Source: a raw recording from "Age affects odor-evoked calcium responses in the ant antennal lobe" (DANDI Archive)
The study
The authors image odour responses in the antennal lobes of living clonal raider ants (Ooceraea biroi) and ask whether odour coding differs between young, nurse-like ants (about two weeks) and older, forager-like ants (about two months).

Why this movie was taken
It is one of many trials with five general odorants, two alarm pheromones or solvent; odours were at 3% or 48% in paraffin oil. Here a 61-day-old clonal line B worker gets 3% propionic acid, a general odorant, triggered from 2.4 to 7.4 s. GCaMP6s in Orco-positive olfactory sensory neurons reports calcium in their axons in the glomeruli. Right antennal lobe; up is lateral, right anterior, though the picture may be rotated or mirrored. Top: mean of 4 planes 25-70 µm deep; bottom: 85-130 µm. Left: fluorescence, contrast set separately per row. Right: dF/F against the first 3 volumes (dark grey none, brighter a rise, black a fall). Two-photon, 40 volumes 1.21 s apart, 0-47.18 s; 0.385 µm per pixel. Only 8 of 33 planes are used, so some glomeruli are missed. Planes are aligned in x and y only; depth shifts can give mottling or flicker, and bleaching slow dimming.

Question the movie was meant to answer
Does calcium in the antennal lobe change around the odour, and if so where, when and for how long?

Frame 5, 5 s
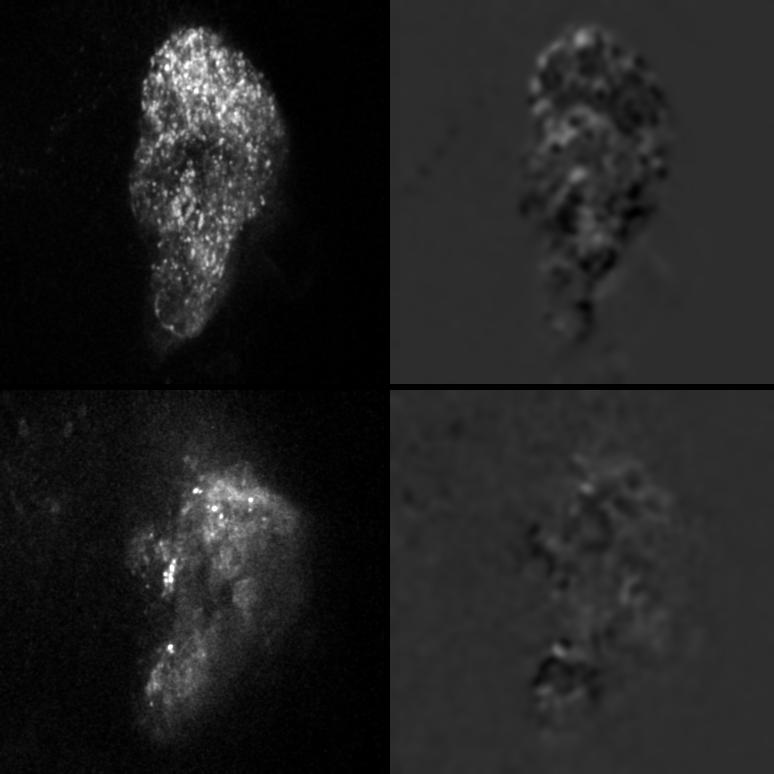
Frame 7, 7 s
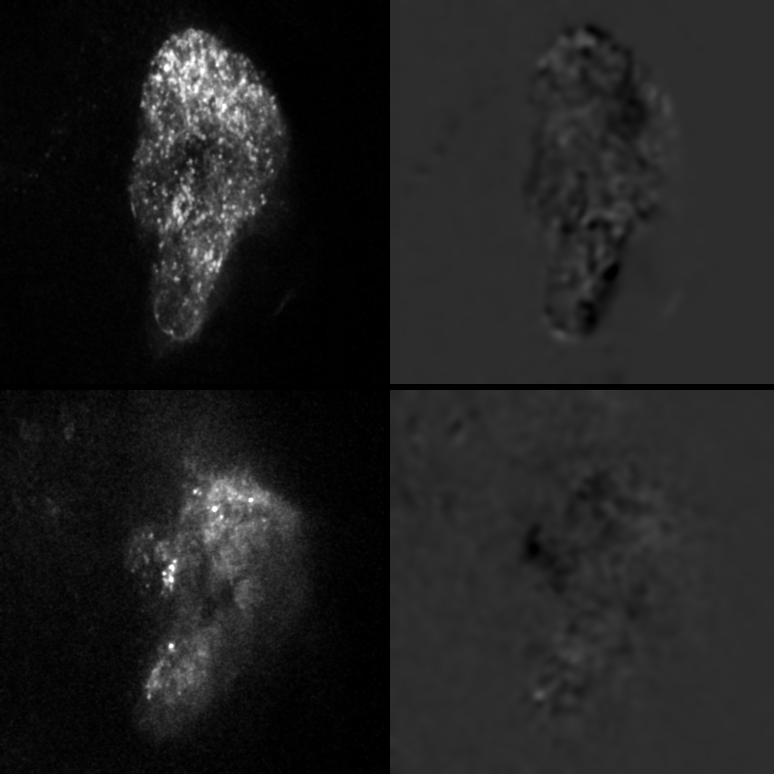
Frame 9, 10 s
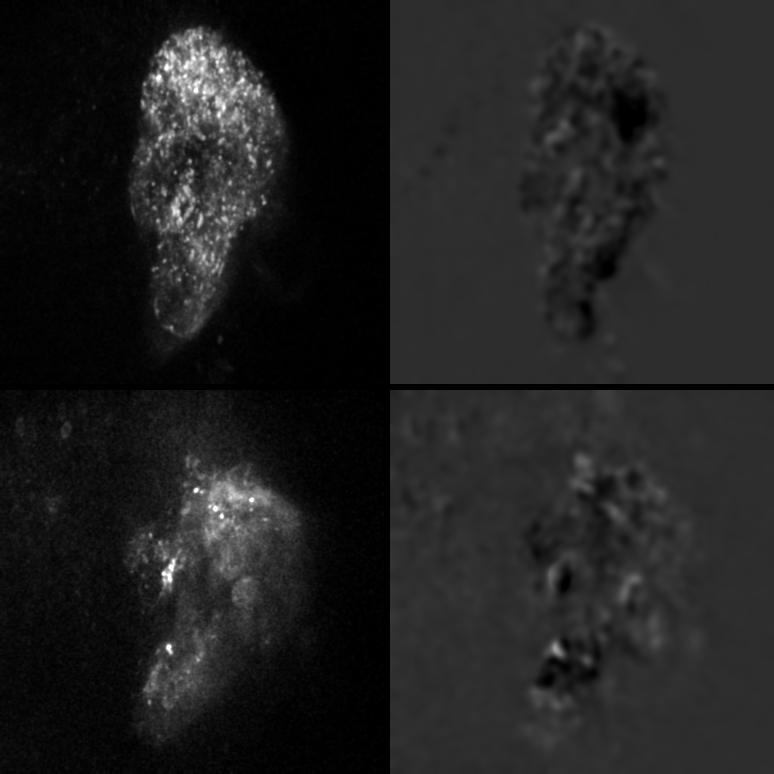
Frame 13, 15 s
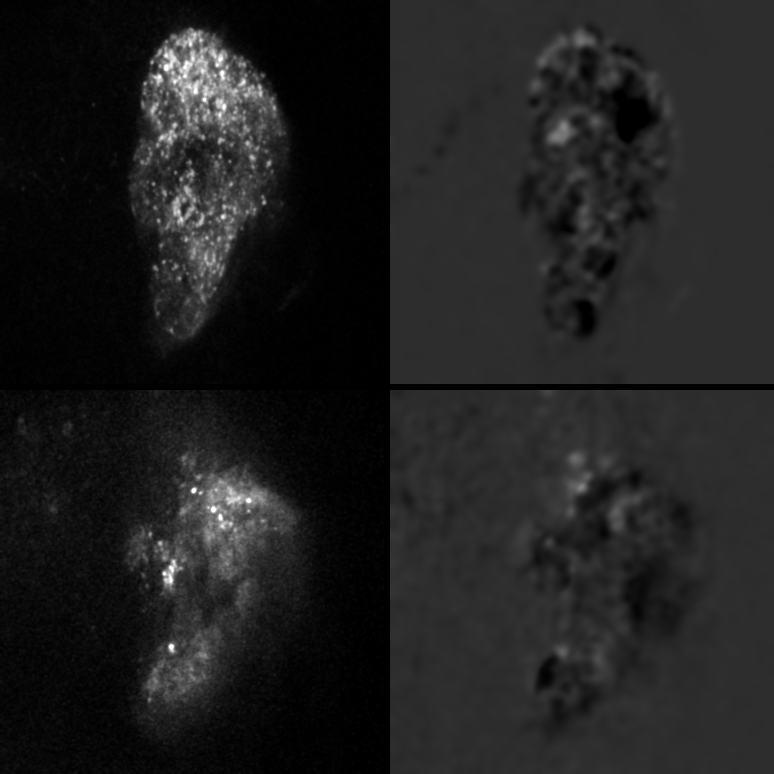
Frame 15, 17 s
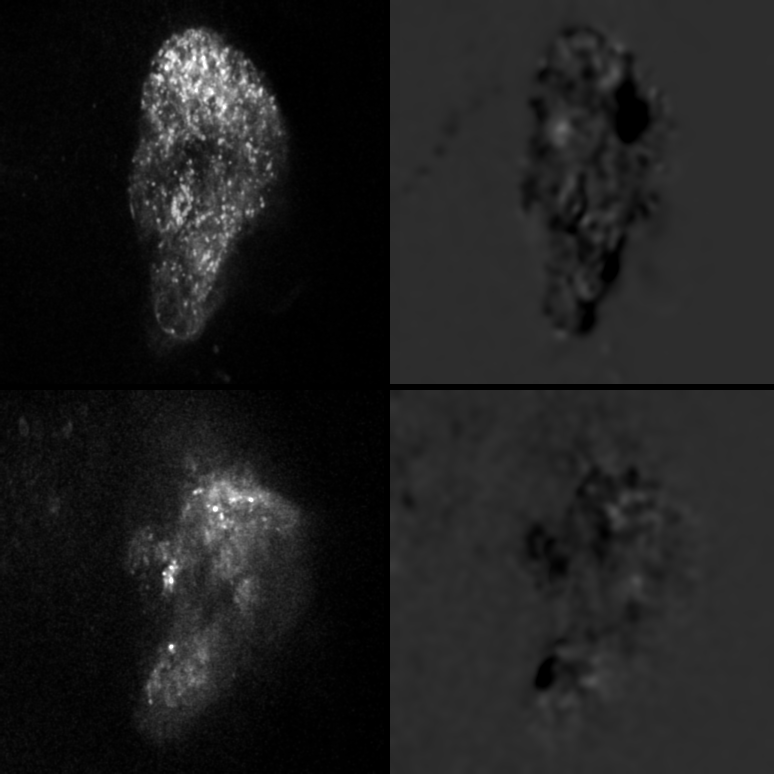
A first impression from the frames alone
One flank glomerulus dims during the odour, keeps falling for seconds after it, and only partly recovers. Seen: the region is about 10% below baseline at 5 s, stands out at 7-8 s when the surrounding mottling is low, reaches about 35% at 19-25 s, and recovers to about 20% by 42-44 s (measurements from the earlier notes). At 7-8 s its puncta keep their resting arrangement, and its mean does not follow the rise and fall of mottling. Inference: tonic calcium probably falls in the terminals of one receptor type, through lower basal firing or presynaptic inhibition. A spontaneous decline is also possible: in another 3% propionic acid trial of this ant the corresponding region brightened slowly. A slow depth shift could contribute.

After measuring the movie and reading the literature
One ant glomerulus dims slowly; odour link unproven
In one trial, a 15-micrometre patch of an ant's smell centre, probably one glomerulus, lost about 40% of its calcium-sensor glow over 20 seconds and regained less than half, but a second trial of the same ant with the same odour showed no such fall, so the odour may not be the cause.

What could not be tested comes first: there were no solvent trials, no third repeat, no full depth stack and no calcium-insensitive channel, and the one same-ant repeat of this odour did not show the effect. So the finding is real as a picture and modest as biology.

In one trial of a 61-day-old worker, a compact patch on the right flank of the superficial antennal lobe, 15 µm across and plausibly one glomerulus, loses fluorescence. It is flat for three pre-odour volumes, 5% down at 3.6 s, 19% at 8.5 s, lowest at -42% at 25.4 s, and back to about -24% by 40-44 s, while its surround stays near baseline.

Brain movement in depth is obvious here, and averaging four planes 15 µm apart could turn a small depth or shape change into a false fall. At 8.5 s, however, the patch's puncta keep their arrangement (r 0.91), and its bright and dim pixels fade alike. In the 12 best depth-matched pairs of volumes it is darker than every one of 308 distant discs in 11, or 10 when matched on its immediate surround. Against this, its small changes track the mottling (r -0.55; about seven points), its puncta pattern degrades with the lobe's at the minimum, the tip falls as far though it mostly fails depth matching, and three lobe-wide components can absorb most of the fall. Depth therefore keeps about 0.2 as sole cause. The patch was chosen for being dark, so its size is biased.

Lower calcium in sensory axon terminals is the likely meaning, by inference. The odour link is weak. In the same ant's other propionic acid trial the matching place shows no fall and later brightens, though that rise is only partly depth-proof; with ethanol it follows the lobe. In one other ant given this odour, a flank region rises robustly from about 17 s, and another region falls by 30% with half its matched pairs outside the far discs. I favour slow, variable tonic calcium (about 0.45) over odour-triggered suppression (about 0.3). Onset near the trigger keeps the latter alive; the authors' check for constant baseline in paraffin oil also speaks against spontaneous drift. Mechanism is untested.

The source paper mentions a very small negative deflection to propionic acid in two glomeruli of young ants, at 48% and shrinking with age, not this large slow fall; its maximum projections favour rises. Slower calcium decreases to odours are known in carpenter ant projection neurons, and GCaMP decreases in fly sensory neurons. What remains new is one unreplicated, very slow case in ant sensory axons. Decisive next steps are all propionic acid repeats and paraffin oil trials of this ant, registered in three dimensions over 33 planes.

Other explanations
(1) Odour-triggered suppression outlasting the odour, by lower basal firing or presynaptic inhibition: about 0.3. For: onset timing; odour inhibition of fly OSNs (PMC5676773); tiny negative deflections to propionic acid in the source paper. Against: 0 of 1 repeats in the same ant and odour, although early movement and depth mismatch weaken that refutation; 18 s of continued fall; 2.4 s baseline.
(2) Depth or local shape change as sole cause: about 0.2. For: slow drift in this movie, increments correlate with mottling, 15 µm gaps between sampled planes, puncta correlation down to 0.53 at the minimum, a comparable depth-like fall at the tip, three lobe-wide components absorbing most of the fall. Against: puncta preserved at frames 8-9, uniform scaling, 11 of 12 lobe-matched and 10 of 12 surround-matched pairs outside all far discs.
(3) Bleaching: under 0.03; neighbours lose little and the region recovers.
(4) In-plane registration, saturation or display scaling: under 0.02; best shift at most 1 px in frames 1-37.

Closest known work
Nearest opened: PMC2841603 (passages): in the ant Camponotus fellah 12% of odour responses were calcium decreases, slower than excitations, with minima as late as 1 s after odour offset; those were projection neurons, reproducible, and far shorter. Left as new: only the sensory-axon site and the slow course (minimum 18 s after offset), in one trial.
PMC11265976 (opened, passages): same line and dataset; very small negative deflections to propionic acid in G2/G3 of young ants at 48%; ours is an older ant at 3%, about -40%, prolonged, unidentified, unreplicated.
PMC5676773 (opened, passages): fly OSNs, odours inhibit basal firing and lower GCaMP signal in glomeruli; a receptor mechanism exists, different species.
PMC13733831 (opened, abstract only): spontaneous OSN calcium activity in clonal raider ant pupae with the same indicator; developmental.
PMC10299490, PMC6957311, PMC4994068 (not opened, search entries only): links between bee glomeruli without odour; odour-evoked inhibition maps with a chloride sensor in flies; presynaptic GABA control of fly OSN terminals.
Hart et al. 2023 (ref. 18): the id tried from memory, PMC10334690, was not in the open collection.

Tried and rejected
Depth shift as sole cause: disfavoured, not excluded; a component of up to about 7 points remains. The claim that the mean ignores mottling: not upheld. Removing lobe-wide components: one or two leave residuals larger than any far disc, three absorb most of the fall, so this counts against or is inconclusive. Exponential onset fit: degenerate apart from an onset near 3.4 s; not used. Loss reappearing in the deep row at the same x,y: not seen (-7% to +9%, no trend, frames 1-37), though most planes are unsampled. Lobe-tip fall and the young ant's flank drift as further examples: rejected, few or no depth-matched pairs stand out. Rises in rec_16038355: only partly depth-proof, so no longer counted as firm. Affine matching of the same ant's trials (r 0.96-0.97) places the region only approximately.

